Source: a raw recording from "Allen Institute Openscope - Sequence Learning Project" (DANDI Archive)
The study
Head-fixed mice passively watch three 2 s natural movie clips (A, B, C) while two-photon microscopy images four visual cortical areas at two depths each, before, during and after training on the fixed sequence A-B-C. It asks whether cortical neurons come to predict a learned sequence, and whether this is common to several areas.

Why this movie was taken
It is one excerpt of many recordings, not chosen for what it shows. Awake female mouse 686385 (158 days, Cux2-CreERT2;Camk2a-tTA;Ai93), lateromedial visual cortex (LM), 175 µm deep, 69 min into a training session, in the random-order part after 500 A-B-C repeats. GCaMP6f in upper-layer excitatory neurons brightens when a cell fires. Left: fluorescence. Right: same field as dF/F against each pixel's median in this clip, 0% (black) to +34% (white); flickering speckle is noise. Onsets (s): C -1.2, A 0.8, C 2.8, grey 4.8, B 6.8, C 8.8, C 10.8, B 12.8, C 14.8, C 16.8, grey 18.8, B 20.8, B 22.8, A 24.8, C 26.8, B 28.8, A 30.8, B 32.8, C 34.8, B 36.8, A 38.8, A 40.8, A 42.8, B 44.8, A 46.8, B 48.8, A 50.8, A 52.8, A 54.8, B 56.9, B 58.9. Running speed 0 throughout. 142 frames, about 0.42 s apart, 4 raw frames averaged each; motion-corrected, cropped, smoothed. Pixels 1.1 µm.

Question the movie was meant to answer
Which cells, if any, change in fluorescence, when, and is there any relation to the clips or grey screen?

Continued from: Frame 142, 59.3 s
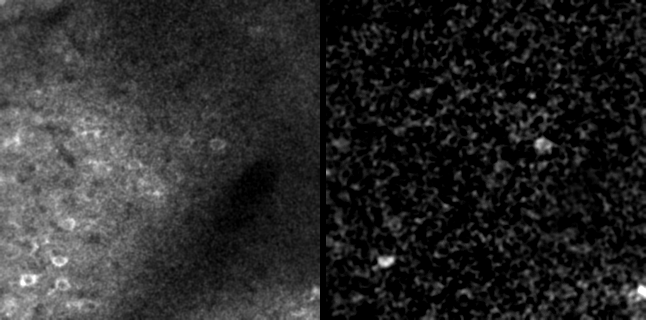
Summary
Layer 2/3 excitatory neurons in LM receive visual and recurrent input. Spikes admit calcium, GCaMP6f brightens, and the signal decays as calcium is cleared. Over this minute firing was sparse: usually none to three cells rose clearly above median, and most signals lasted one or two frames. Silence does not prove absence of spikes: in V1 of this mouse line only about 40% of single spikes were detected even with high-resolution imaging (PMC8060029). Strong bursts came with clips (3.4, 7.1, 27.3, 35.3 s), in grey (19.3 and 19.8 s), and in the brightest ringed soma at 45.0 and 51.3–51.7 s. Between them, as at 18.5 and 46.7 s, the population was almost silent. Neuropil rose diffusely from 12.6 to 15.1 s, peaking 9% above its mean at 14.3 s, and again near 21.9 and 45.0 s. Vessels and resting rings stayed in place and kept their contrast during nearly all these events, so most are real activity rather than brain movement; a slight focus change may have helped at 43.7 s.

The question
Individual cells clearly change, and a few relate to clips. A cell at the field's edge rose by 53 to 107% at 3.4, 17.2, 27.3 and 35.3 s, each 0.4 to 0.6 s into C, in four of seven C onsets and in none of the A, B or grey presentations. Shuffling clip labels across the 12 recurring cells gives such a result about 1% of the time. A soma with a thick process fired 0.2 to 0.3 s into B at 7.1, 13.0 and 37.0 s, three of eleven B onsets, and clearly at no other time; this is suggestive only. Most other repeating cells, such as the brightest soma and the one past the end of the broad vessel, fired across clips. Grey did not silence LM. In the trained-order A-B-C run (from 30.8 s) the edge cell fired after C began, not before, so anticipation gains no support.

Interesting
1. The C-linked edge cell fires at a fixed moment but misses three of seven onsets. A feature 0.4 to 0.6 s into C could drive it only when gaze or brain state allows. I am fairly confident of the link and unsure of the cause. All C repeats in the session, with eye tracking, would test it; responses to C outside the trained order would separate image drive from prediction.

2. Neuropil averaged about 2% higher during B than during other stimuli, mostly in sensor-rich tissue and much less over the broad vessel. Shared input evoked by B could do this; scattered screen light could add a small part. My confidence is moderate, because the comparison was made after seeing the data. Session-wide averages and a region without sensor would test it.

3. The soma with the thick process fired most at the first B onset (86%), then 47 and 41%, with little or nothing at other B onsets. Adaptation, fluctuating arousal or chance could explain this. Pupil size and all B onsets in the session would separate them.

